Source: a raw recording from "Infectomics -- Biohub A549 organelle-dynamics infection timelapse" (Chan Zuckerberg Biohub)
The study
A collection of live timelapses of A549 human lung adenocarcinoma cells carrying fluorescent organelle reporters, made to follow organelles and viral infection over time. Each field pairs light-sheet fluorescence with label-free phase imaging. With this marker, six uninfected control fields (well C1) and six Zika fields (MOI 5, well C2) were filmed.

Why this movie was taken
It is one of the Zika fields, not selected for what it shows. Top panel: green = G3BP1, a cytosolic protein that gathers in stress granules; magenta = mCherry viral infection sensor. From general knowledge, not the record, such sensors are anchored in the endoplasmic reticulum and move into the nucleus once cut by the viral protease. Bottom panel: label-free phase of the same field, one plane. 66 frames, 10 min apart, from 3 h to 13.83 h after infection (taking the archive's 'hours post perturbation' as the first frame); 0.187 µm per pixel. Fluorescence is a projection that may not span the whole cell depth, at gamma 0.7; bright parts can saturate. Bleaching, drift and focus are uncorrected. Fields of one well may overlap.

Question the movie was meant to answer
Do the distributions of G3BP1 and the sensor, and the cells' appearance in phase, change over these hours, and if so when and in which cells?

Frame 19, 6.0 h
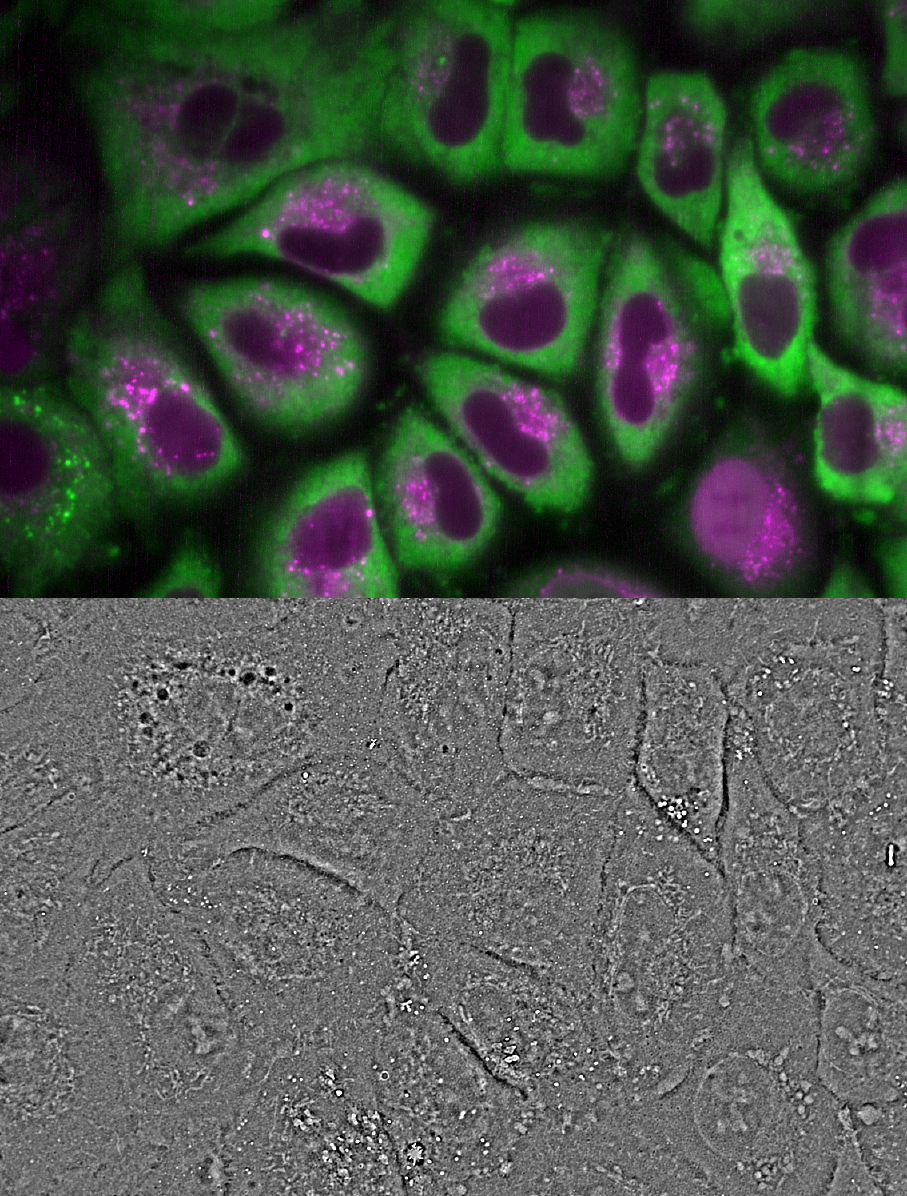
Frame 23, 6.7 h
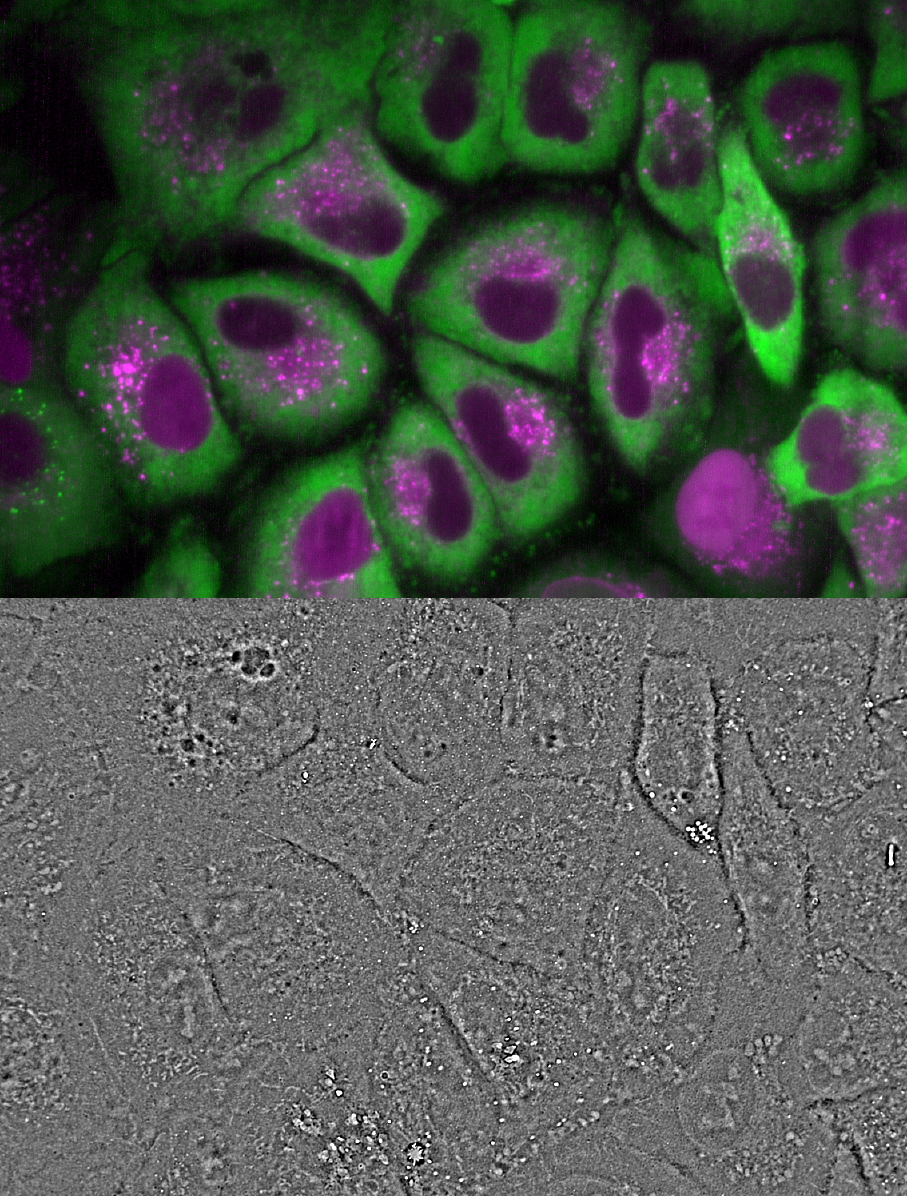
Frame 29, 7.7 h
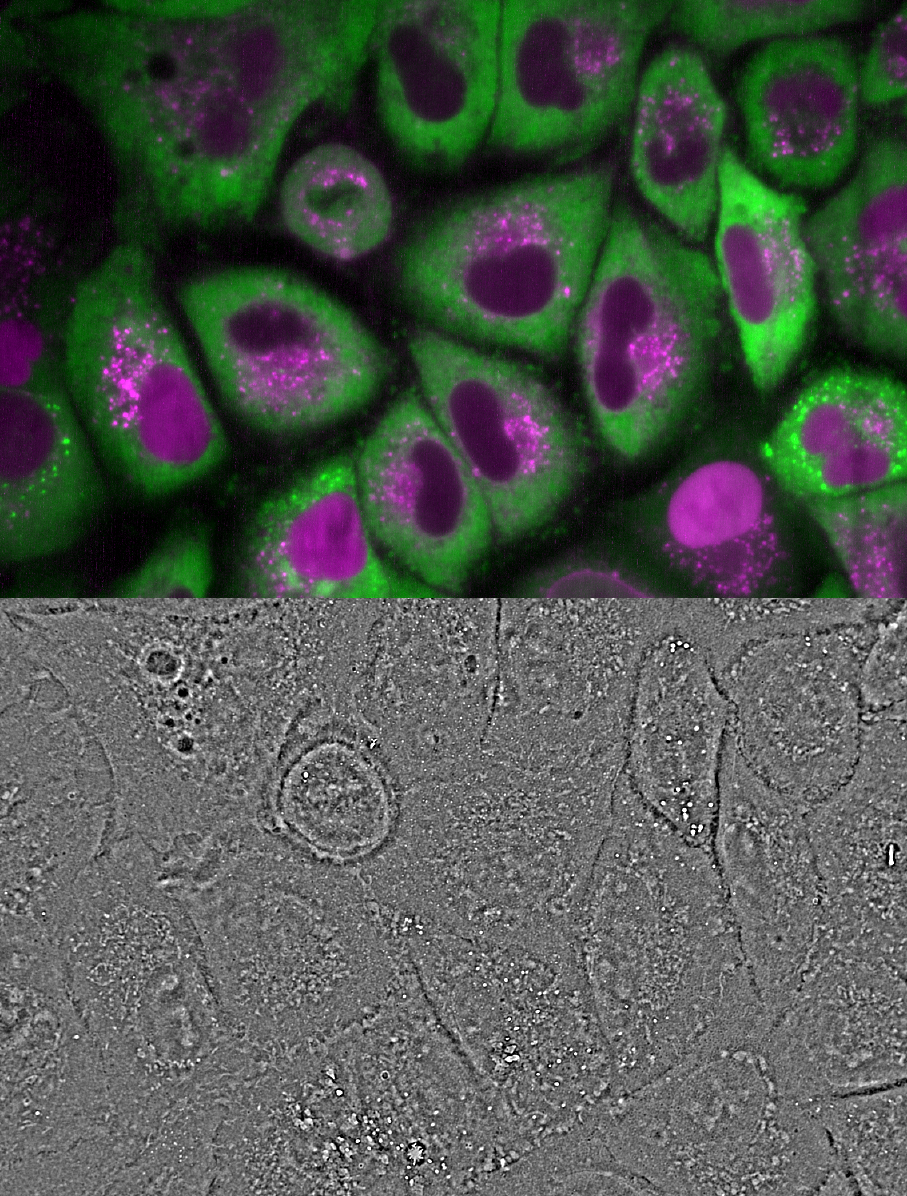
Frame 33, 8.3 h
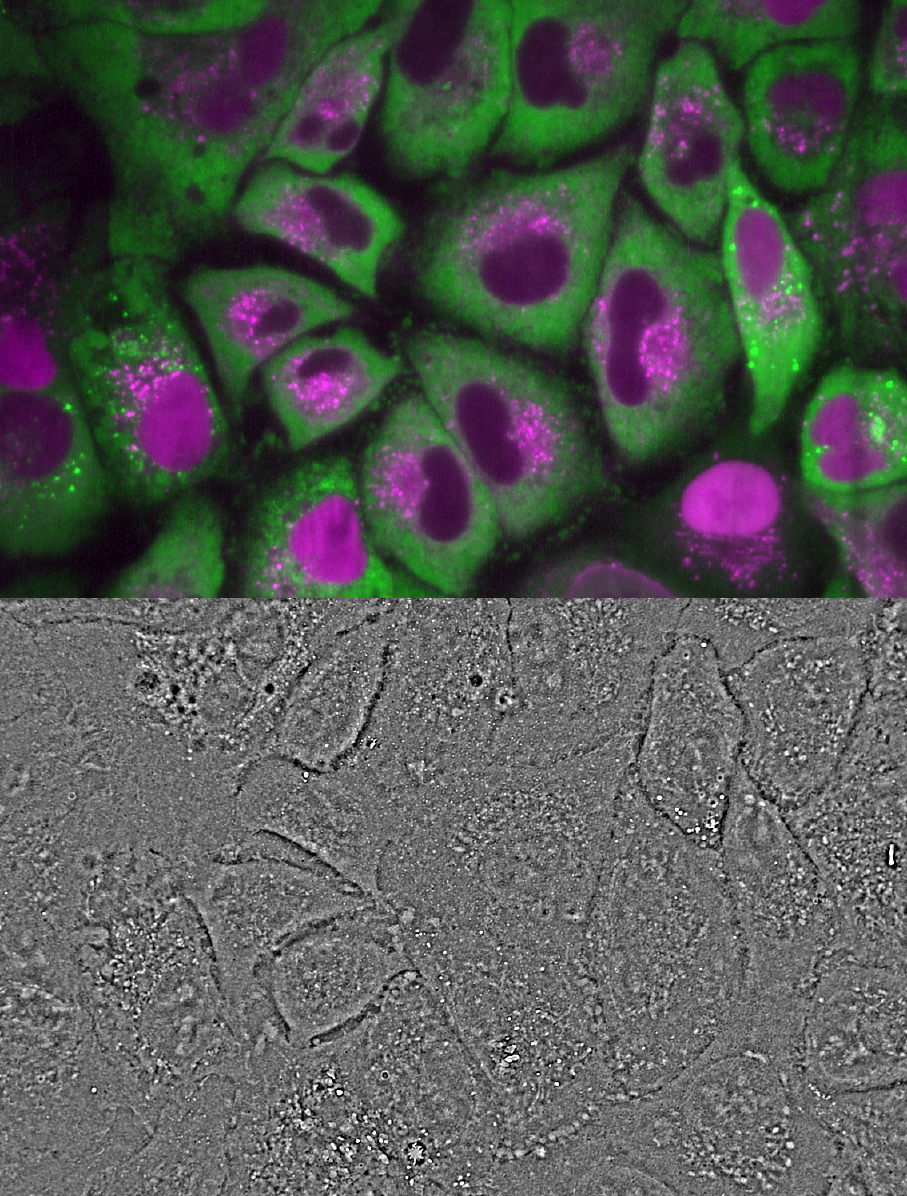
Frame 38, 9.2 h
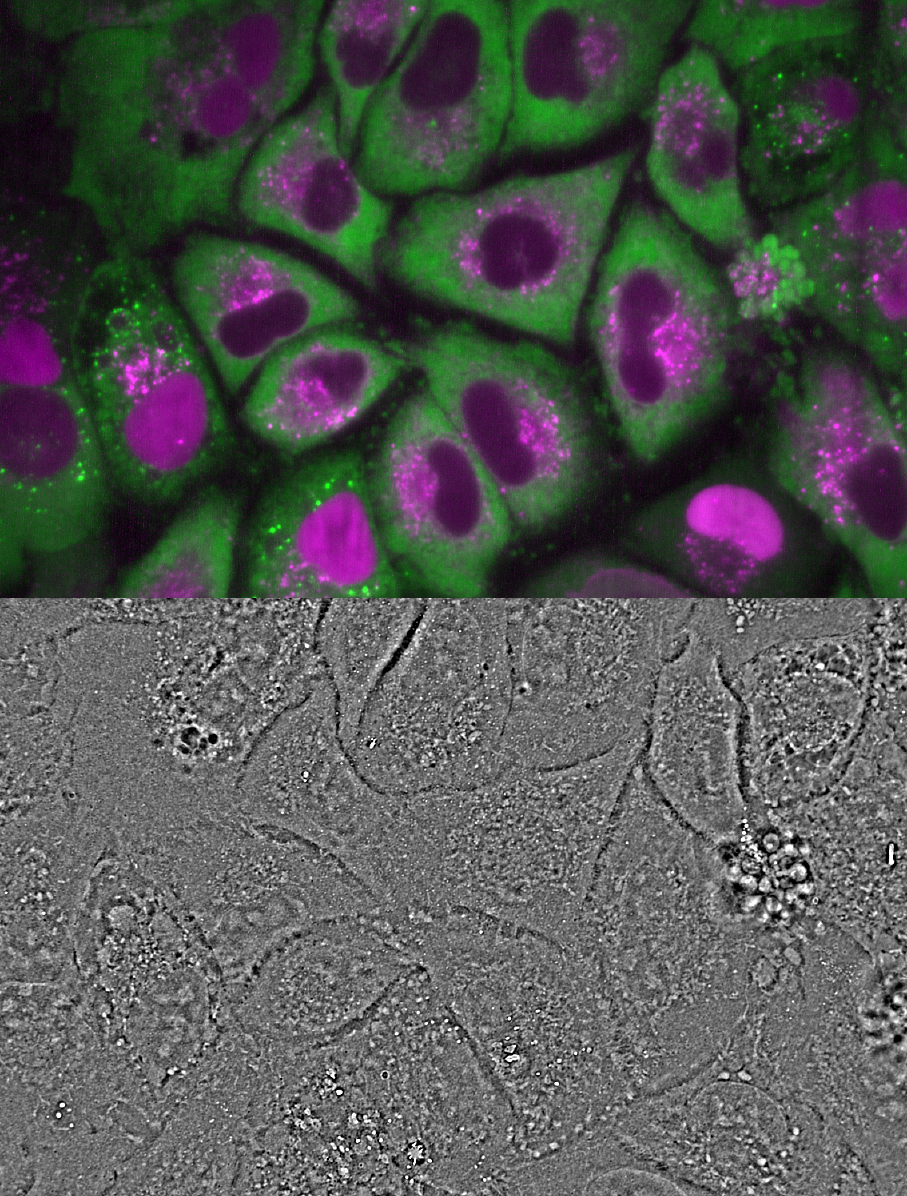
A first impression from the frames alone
A contiguous patch of cells shows no protease response for the whole movie despite MOI 5. Seen: the central neighbours carry sensor puncta and a perinuclear haze, so they can report. Yet none fills its nucleus, forms clear granules or dies, while cells on several sides do all three. The patch grows by repeated division. Established: Poisson infection at an effective MOI of 5 would leave under 1% of cells uninfected, scattered at random. Inference: the effective MOI is much lower in these cells, the patch is a clone with heritable resistance or low receptor, its crowding limits virus access, or infection there is abortive or slower. Paracrine interferon is possible but would have to act early.

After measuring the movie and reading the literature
Uninfected-looking cells sit together amid Zika-infected neighbours
In this Zika-treated field nine neighbouring lung cells and their daughters showed no clear sign of viral protease activity for 11 hours while cells around them did, but four other fields also held many silent cells without a clear patch, so the likeliest account is that about half the cells were not infected, or not yet.

The first reader saw something real, but what it says about infection is untested: there is no viral RNA or antigen measurement. In the centre of this field, nine founder cells and their daughters carry the sensor in puncta and around the nucleus, and in 0 of 9 families does it fill a nucleus by 13.8 h. Eight founders around them do turn positive; those tracked reach nuclear/perinuclear ratios of 2.6-5.6, mostly crossing threshold at 6.3-7.7 h. Seven patch divisions and no patch death were seen. The claim about granules rests on the eye, because an automatic spot count did not separate the groups.

The reader's explanations are less secure. Silent cells are common: across five Zika fields 62 of 124 hand-labelled cells were positive at 9-10 h, 32% to 74% by field. If silent means unhit, effective multiplicity is about 0.7, and these cells are not exceptions to a working MOI of 5. The reader listed this possibility and it is the best one. Some silent cells are merely slow: 4 of 44 initially negative tracks converted at 10.5-12.8 h, and a published A549 Zika reporter at MOI 10 shows positives rising to 28 h (PMC5850402). The movie ends before that.

Is the patch more than chance? Here, like cells neighbour like more than under random relabelling (p=0.004, post-3 h sisters collapsed), but the field was chosen for its patch, labels were unblinded, and the largest negative cluster at frame 37 is not unusual (p=0.375). Of four other fields, none is significant, though all lean the same way (p 0.08-0.35). In C2_000002 two neighbours divide together, one giving two positive daughters and the other two negative. All 14 divisions scored gave like sisters. This cannot separate inheritance of virus from inheritance of susceptibility, and earlier lineage is unseen.

Measurements against a simple 'uninfected' reading should be stated. The patch ratio begins above control, and drifts from 0.72 to 1.02 between frames 27 and 65; one daughter peaks at 1.76. Nuclear intensity itself stays flat, so a filled nucleus is excluded but weak, slow or abortive infection is not. One positive cell is tinted at 3 h, earlier than published onsets, so the clock or the sensor baseline is uncertain.

Projection can add overlying puncta to a nucleus but could not plausibly hide a filled one. All Zika fields share one well. Neighbourhood effects on infection are established for other viruses, as PMC10374626 states, and remain a minor rival.

Conclusion: a real patch, best explained by incomplete and asynchronous infection, already visible in published Zika reporter work. Endpoint viral staining and blinded, lineage-aware mapping of independent wells would decide the rest.

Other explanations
1. Local context or a pre-existing clone lowers infection (about 13%). For: at 3 h the patch is a compact islet of small cells; clustering is significant here, and all four other fields lean the same way. Against: 0 of 4 of those is significant; positives fill the centre in C2_000002 (median radius 204 px, negatives 335); two neighbours there divide together near f28, one giving two positive and the other two negative daughters. Local density, receptor and pre-3 h lineage untested.
2. Infected but slow or abortive throughout the patch (about 10%, overlapping the leading account). For: 4 of 44 late converters; slight late N/C rise in the patch; PMC5850402 sees positives rise to 28 h. Against: patch nuclear intensity is flat and 0 of 9 founder families converted.
3. Paracrine interferon (about 2%). Most tracked positives switch at 6-8 h, early for interferon from these cells; timing argument, untested.
4. Sensor failure, focus, bleaching or projection (about 2%). Patch cells have puncta, perinuclear signal and sharply outlined dark nuclei in the same frames in which positives are detected. Whether each patch cell's sensor can be cleaved is untested.

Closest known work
Nearest: PMC5850402 (opened). A549 cells with a ZIKV protease-cleaved NLS-GFP reporter, MOI 10, every 10 min; first translocation 8-9.5 h, nuclear-GFP fraction rising within 28 h then plateauing, and cells without translocation in the same culture mostly surviving. Same: reporter-negative survivors beside dying positives at high nominal MOI. Left as new here: only that the negatives cluster in one of five fields and that 14 of 14 scored sister pairs agree; no spatial or lineage analysis appeared in the passages read.
PMC9640912 (opened): DENV reporter in U2OS, MOI 10, onset about 8 h, half-maximum about 14 h on average; different virus and cell.
PMC5826272 (opened): single-cell dengue/Zika in Huh7, very variable viral RNA, infected fraction rising with time and MOI; no positions. No uninfected cells at late times, which fits delayed infection better than lasting escape.
PMC10374626 (opened): HSV-1 in HeLa; states, citing Snijder 2009 and Zhu 2009 (neither opened), that cell cycle, size and neighbourhood affect infection, and uses islet edge and local density as predictors.
PMC7349056 (opened) and PMC7290589 (abstract only): interferon induction by, and restriction of, ZIKV in A549.

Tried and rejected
Fixed field-position artefact: rejected, positives occupy the centre in C2_000002. Sensor absent: rejected by puncta and perinuclear signal. Subthreshold response: not fully rejected; patch N/C is above control (about 1.0 against 0.7) but already 1.13 at f3, and nuclear intensity is flat. Projection: overlying puncta can raise N/C, as in the early false crossing, and thickness affects the ratio, but it could not plausibly hide a filled nucleus seen as a dark disc; display saturation caps bright positives, so it would shrink, not create, the difference. Excerpting: clustering was tested on a field chosen for its patch. Granule count did not separate groups. Two guessed ids for the population-context paper returned unrelated papers. Segmentation misses nuclei, so spatial labels were placed by eye, unblinded.

